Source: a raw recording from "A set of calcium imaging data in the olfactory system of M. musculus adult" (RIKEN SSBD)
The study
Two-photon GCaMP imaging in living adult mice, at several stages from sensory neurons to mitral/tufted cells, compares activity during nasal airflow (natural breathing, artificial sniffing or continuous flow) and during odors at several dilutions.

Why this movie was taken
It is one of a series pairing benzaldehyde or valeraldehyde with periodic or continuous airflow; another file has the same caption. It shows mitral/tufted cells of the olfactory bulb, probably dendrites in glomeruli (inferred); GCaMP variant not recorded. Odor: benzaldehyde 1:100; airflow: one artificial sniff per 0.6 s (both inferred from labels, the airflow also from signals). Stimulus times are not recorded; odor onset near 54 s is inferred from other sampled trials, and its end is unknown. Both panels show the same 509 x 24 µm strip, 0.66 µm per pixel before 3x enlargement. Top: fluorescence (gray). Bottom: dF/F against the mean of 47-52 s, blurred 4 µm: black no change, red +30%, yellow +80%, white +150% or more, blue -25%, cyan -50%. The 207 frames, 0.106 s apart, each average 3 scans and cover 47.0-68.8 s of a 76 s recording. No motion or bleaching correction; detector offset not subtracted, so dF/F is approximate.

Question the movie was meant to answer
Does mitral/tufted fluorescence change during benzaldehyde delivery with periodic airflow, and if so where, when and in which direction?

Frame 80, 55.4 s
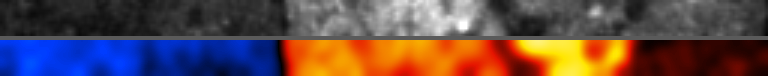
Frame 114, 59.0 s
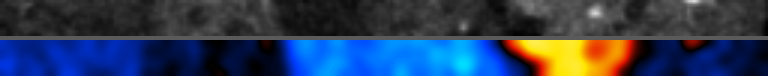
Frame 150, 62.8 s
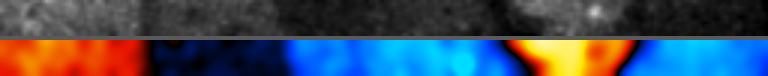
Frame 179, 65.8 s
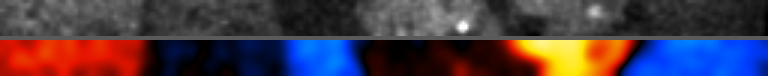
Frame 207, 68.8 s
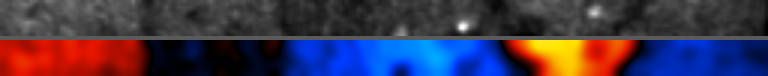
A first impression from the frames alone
Rhythmic odor response turns into a long, nearly unmodulated plateau after the presumed odor end. Seen: the gap glomerulus is near baseline before 54.7 s, then gives about ten strong sniff-locked pulses. Near 61 s it dips to about 55% for a few tenths of a second, climbs back to about 100% over roughly a second, and then sags to about 70% by 68.8 s with only weak pulsing. The kymograph shows the dip as a distinct dark band followed by a smooth plateau. Inference: the dip followed by a slow rise is not what simple calcium decay or monotonic odor washout would give, so a second process probably takes over. Candidates are persistent sensory firing, a slow output-cell or glomerular network current, or odor trapped in mucus that no longer depends on each sniff. My notes record the same plateau after benzaldehyde in continuous airflow and almost none after valeraldehyde.

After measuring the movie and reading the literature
One glomerulus stays active after odor likely ends
In one mouse's smell-processing center, one cluster of output-cell branches pulsed about ten times with benzaldehyde and then, after the odor probably stopped, stayed bright and nearly steady for at least eight seconds, in three of three benzaldehyde recordings but none of three with another odor that drove it four to six times less.

A glomerulus is a ball of nerve endings where sensory axons of one receptor type meet mitral and tufted cell dendrites. Cause cannot be tested here: there is no odor log and no sensory recording. What can be tested is the signal, and it holds in three of three benzaldehyde movies from what appears to be one field in one mouse.

One glomerulus is dark at rest and follows ten odor pulses. When the odor apparently ends, at about 60.3-60.8 s, it does not switch off. In the main movie it falls to 0.38 of its pulse height at 60.97 s, regains most of the loss in 0.3 s, then holds 0.69 and sags to 0.53 by 68.8 s. Across the three benzaldehyde movies the plateau is 0.88-0.92 of the preceding cycle mean; with valeraldehyde it is 0.08, 0.11 and 0.38, the last being a weak tail. Valeraldehyde drove this glomerulus four to six times less, so odor identity and strength are not separated. Strength alone is not enough in other glomeruli: the center with valeraldehyde in continuous airflow falls from dF/F 0.70 to 0.07.

The same pixels decay within 0.3-0.7 s between pulses, so the indicator is not simply slow. Clipping, drift and light from neighbors do not explain the plateau. Three-scan averaging is too brief to hide pulses, and they remain visible elsewhere. The plateau's end lies outside the clip.

Modulation by the continuing airflow drops six to eight fold but does not vanish. In the two periodic movies this argues against vapor lingering in the tube. It cannot do so in the continuous movie. Steady drive from benzaldehyde held in mucus, or prolonged sensory signaling, is my best guess at 45%. Against it, the left glomerulus is released almost at once. A sustained output-cell or network current is the main rival at 25%; published mitral responses outlast sensory input. Release from inhibition could help the rise but hardly creates activity in a glomerulus silent at rest.

The first reader took the dip as evidence of a second process. That is only partly supported. In continuous airflow eight of nine ordinary troughs are as deep as the dip, and in the main movie one of nine is. A skipped pulse with tonic drive behind it suffices. The rise without an odor pulse does exclude plain monotonic decay, if odor really ended then.

The record carries no paper. The likely source, recalled as Iwata and colleagues 2017, could not be opened and may plot these traces. The nearest opened paper, PMC6597857, reports prolonged output and incomplete odor clearance. What remains is this switch from pulses to a steady plateau in one glomerulus.

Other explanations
1. Output-cell or external tufted network after-activity outlasting sensory input (about 25%). For: smooth, rises after the dip; prolonged mitral excitation beyond sensory input is published (PMC6597857). Against: median mitral response there is about 1.3 s, though the prolonged component often exceeds 4 s; input was not imaged here.
2. Residual vapor in the nose line (about 15%). For: no detector; steady residue would suit continuous movie 113, and different stickiness could explain the odor difference. Against: with periodic airflow it should arrive in pulses, yet modulation drops about 6-8 fold in 2 of 2 movies. That test cannot be applied to 113.
3. Release from lateral inhibition at odor end (about 12%). For: the right glomerulus collapses at 60.65-61.2 s, just before the gap rises, and the left rises too (dF/F 0.24 at 61.5-63.5 s). Against: the gap has almost no resting activity to release, and its plateau continues while the center recovers.
4. Slow indicator decay, focus change, bleed-through, saturation, averaging (about 3%). Against: 0.3-0.7 s decay in the same pixels, rise after the dip, matching maps, small drift, repeat trials.

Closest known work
Nearest: PMC6597857 (passages read): artificial inhalation with two-photon imaging; prolonged mitral excitation outlasting any sensory input, often beyond 4 s, and brief post-odor transients attributed to incomplete clearance. Same: prolonged output, clearance concern. Left as new: in one glomerulus, pulse-following replaced at odor end by at least 8 s of nearly steady signal near its cycle mean, for one of two odors.
PMC8578712 (passages read): sniff-linked and tonic glomerular signals during odor.
PMC3578271 (passages read): transient OFF responses in juxtaglomerular cells; different cells.
PMC3610170 (passages read): sniff bursts at offset can mimic responses in awake mice; here airflow is artificial.
PMC7335155 (passages read), PMC7073388 and PMC4585128 (passages read): no matching result in the passages read. PMC10957668 and PMC6397952 (opened): no match found.
Patterson, Lagier and Carleton 2013, odor afterimage: recalled, not opened, not found. A lead that post-odor activity as such is known.

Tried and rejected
Indicator decay, saturation, drift and bleed-through. Dip as a special inhibitory event: fits a skipped pulse, absent with continuous airflow. Strong odor response alone as the cause: other strongly responding glomeruli leave no plateau. My first draft said valeraldehyde drove the gap 7-8 times less; that compared movies with different display scales. Decoded dF/F gives about 4 times (periodic) and 6 times (continuous). Phase shift of the residual modulation: first plateau peaks come about 0.25 s later than predicted, but the clock fits 0.600 or 0.610 s, so no claim. 
Averaging and excerpting: each frame averages 3 scans over 0.106 s, too short to hide 0.6 s pulses, and pulses are visible in the same frames elsewhere; the clip omits 68.8-76 s, so the plateau's end is unseen. Motion was checked through one bright spot only. Ten searches found no direct match.

